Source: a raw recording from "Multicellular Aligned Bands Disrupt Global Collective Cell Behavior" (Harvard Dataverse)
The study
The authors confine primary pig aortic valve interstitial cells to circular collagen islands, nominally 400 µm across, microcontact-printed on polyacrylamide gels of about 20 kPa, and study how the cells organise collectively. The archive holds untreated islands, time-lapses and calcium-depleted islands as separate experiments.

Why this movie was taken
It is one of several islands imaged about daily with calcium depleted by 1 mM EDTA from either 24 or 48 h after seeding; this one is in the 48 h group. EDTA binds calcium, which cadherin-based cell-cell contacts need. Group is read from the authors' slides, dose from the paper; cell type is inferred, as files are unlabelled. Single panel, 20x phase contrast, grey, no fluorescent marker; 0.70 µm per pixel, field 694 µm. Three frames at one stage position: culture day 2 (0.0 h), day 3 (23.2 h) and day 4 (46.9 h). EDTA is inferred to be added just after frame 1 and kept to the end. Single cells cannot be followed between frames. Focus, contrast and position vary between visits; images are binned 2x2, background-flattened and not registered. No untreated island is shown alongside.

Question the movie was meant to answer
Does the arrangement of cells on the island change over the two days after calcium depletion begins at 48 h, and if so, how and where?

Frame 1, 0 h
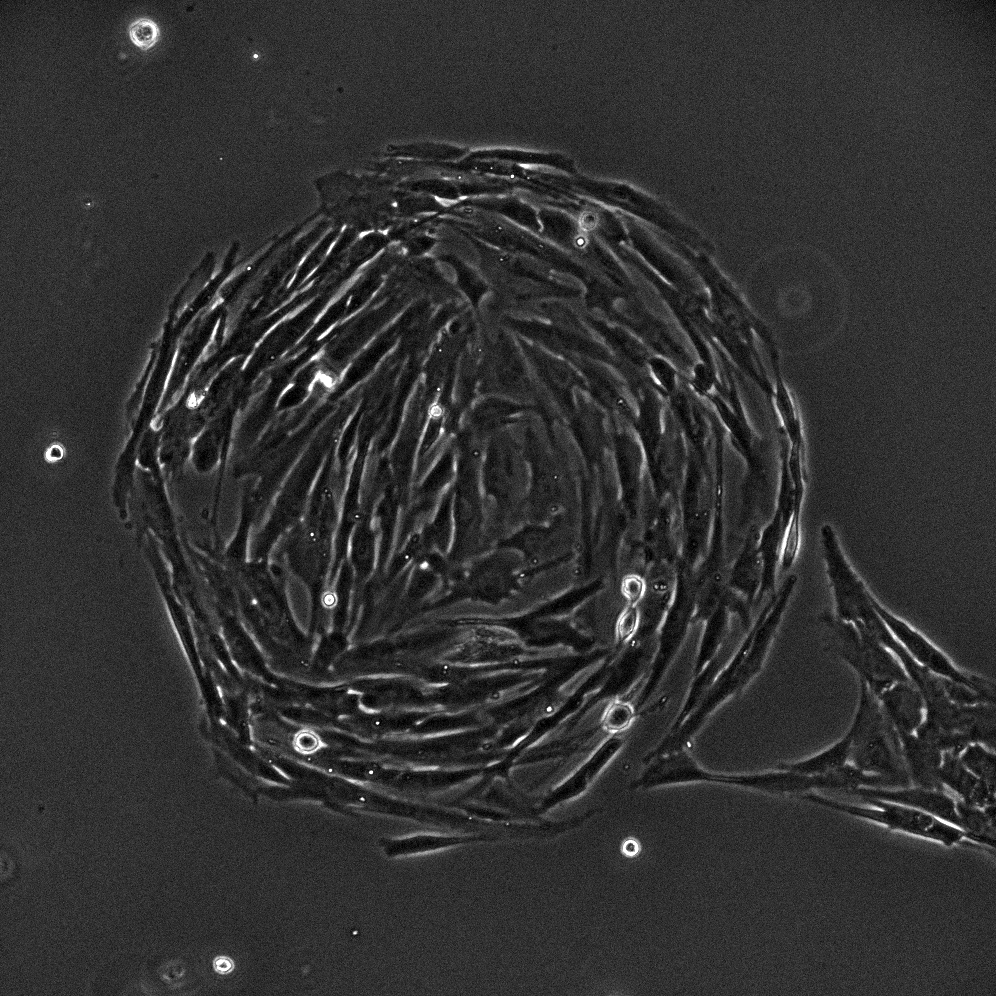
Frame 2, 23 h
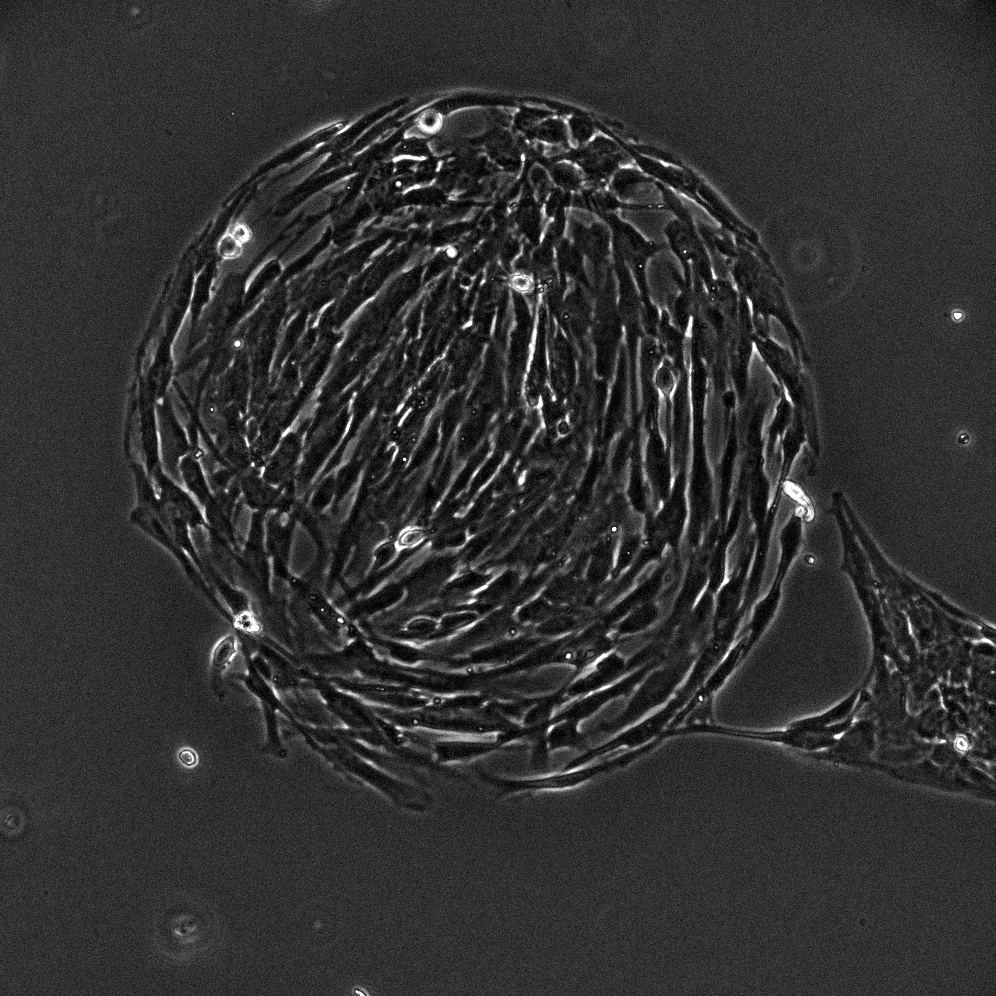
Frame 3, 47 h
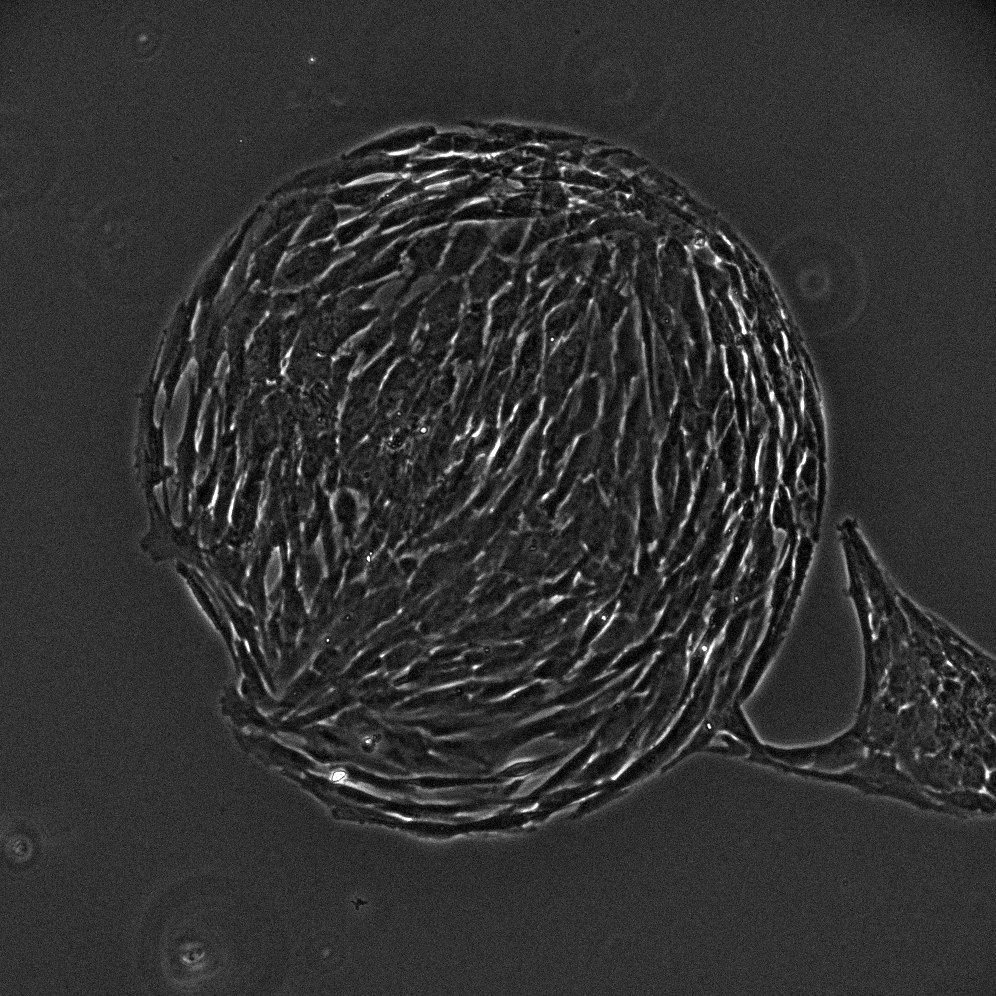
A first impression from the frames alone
The two convergences become nearly antipodal, and mostly the upper one moves around the rim. Seen: measured by eye from the island centre, the angle between the convergences widens from very roughly 145 to 155 to 170 degrees. The lower one keeps almost the same bearing and only moves outward. The upper one moves outward and then clockwise along the band. The line joining them starts off-centre and ends close to a diameter. Established: a disc with edge-aligned cells needs total winding of +1, and two +1/2 defects that repel each other settle opposite each other. Inference: the sideways shift at 47 h, which the notes ascribe to crowding, could be the free defect moving away from a partner held near the recess. Rigid rotation of the sheet would have carried both, and the bridge foot did not turn clockwise with the upper defect. If right, the cell layer kept relaxing elastically during the inferred calcium depletion.

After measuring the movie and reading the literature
Two cell-alignment convergence points end up nearly opposite
On one of one island followed in full, the two points where rows of heart-valve cells converge went from very roughly 135-142 to about 167 degrees apart over two days, mostly because the upper one shifted round the edge; two other islands that could be tested did not do this, and what caused it is untested.

Missing tests come first. No untreated island, hourly path, flow field or proof of cadherin loss was available, so no cause is established; and the pattern did not repeat in the two islands where it could be tested.

Long cells on a disc follow its edge, so the layer must hold alignment faults with total winding +1. On this one island they are two comet-like +1/2 defects, upper and lower left, in all three frames. Their separation is 135, 154 and 167 degrees at 0, 23 and 47 h. Restricting to analyses that find exactly two defects gives 142, 153 and 167, with a first-frame range (129-171) that overlaps the last, because frame 1 also holds a weak extra +/- pair. The widening is therefore probable rather than precise. Firmer is that the upper defect turned 33 degrees clockwise (95% of draws 17 to 45) while the lower kept its bearing within about 9, and that both moved from 0.6 to 0.8 of the radius. Synthetic positions were recovered within about 3 degrees; landmarks, compared by eye, leave room for about 4 degrees of rotation. The frames are single exposures, so projection or averaging is not the source.

Elastic relaxation is only partly supported. Repulsion has the right sign. But its torques are equal and opposite, and in the second day the lower defect turned clockwise or not at all; pinning must be assumed. The strong-anchoring optimum is 0.669 R (PMC8767198), and at the observed 0.8 R that model pulls inward. Its energy does not clearly fall, unless R is 10% larger.

What else changed is that the interior became one aligned domain (order 0.57 to 0.90) with less bare area (17 to 6%), and its axis turned about 10 degrees clockwise. The convergences are then its two ends. This account also has a fault: the ordering was complete by frame 2, before the clearest sideways move. Rim-band thickening, which I had favoured, was contradicted: tangential order at 0.7-0.8 R fell from 0.92 to 0.69.

Elsewhere, ROI12 gave about 152, 125 and 137 degrees and ROI17 116, 127 and 125 on days 1-3, often from under half or about half of draws; three other islands have holes or bites.

Two opposed +1/2 defects in cell discs are known, and edge alignment after calcium chelation is reported (PMC8478414). The source paper could not be read. This is a single case of a known kind, of low interest until controls exist.

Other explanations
1. Elastic repulsion with the lower defect pinned at the recess (first reader), about 20%. For: torque sign; lower bearing unchanged overall. Against: torques are equal and opposite, so a free lower defect should turn anticlockwise in step 2; measured -6 deg (-17 to 2). Pinning is assumed, not tested.
2. Active drive or shared clockwise turning plus some widening, about 15%. For: pair mean bearing 161, 156, 144 and interior axis 70, 64, 59, both clockwise. Against: lower turn unresolved; no flow data; in a contractile myoblast sheet +1/2 defects move tail-first (PMC10019763), here inward, opposite to what is seen.
3. Replacement of the upper defect by another, about 10%. For: extra pair in frame 1, disordered upper zone in frame 2, daily sampling. Against: a +1/2 lies near the top in every frame.
4. Registration or fitting artefact, below 5%: landmarks agree within about 4 deg by eye, synthetic recovery good.
5. EDTA effect: cannot tell, no control.

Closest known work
Nearest, PMC8767198 (opened): reviews and extends Duclos et al. 2017 (not opened, not found), in which spindle-shaped cells in discs hold two +1/2 defects, modelled symmetric about the centre with optimum 0.669 R, consistent with experiments. Same: two +1/2, edge alignment, final opposition. Left as new: only the day-by-day, uneven approach and the 0.8 R end point, in one valve-cell island in inferred EDTA.
PMC8478414 (opened): EGTA-treated rat embryonic fibroblasts and 3T3 cells in circular patterns align round the edge at 48 h, so edge alignment without calcium-dependent adhesion is known. No defect paths in passages read.
PMC10019763 (opened): contractile myoblast sheets with motile and stationary +1/2 defects; different cells, no disc pair in passages read.
PMC5789434 (abstract only): 1/2 defects gather near the boundary leaving a uniform centre; liquid-crystal theory, not cells.

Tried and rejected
Rim-band thickening, which I had offered as part of the cause, was measured and rejected. First circle fit was pulled by the bridge. Signs in a check inverted, corrected. Concentric-ring check uninformative, since a +1 core is not counted as 1/2; replaced by synthetic two-defect discs. Ring matching failed in frame 2. A check returned nothing, rerun as 34 and 35. Detector hits inside empty holes of ROI5 and ROI13 discarded. A claim that elastic energy rises was dropped because it reverses with R 10% larger.

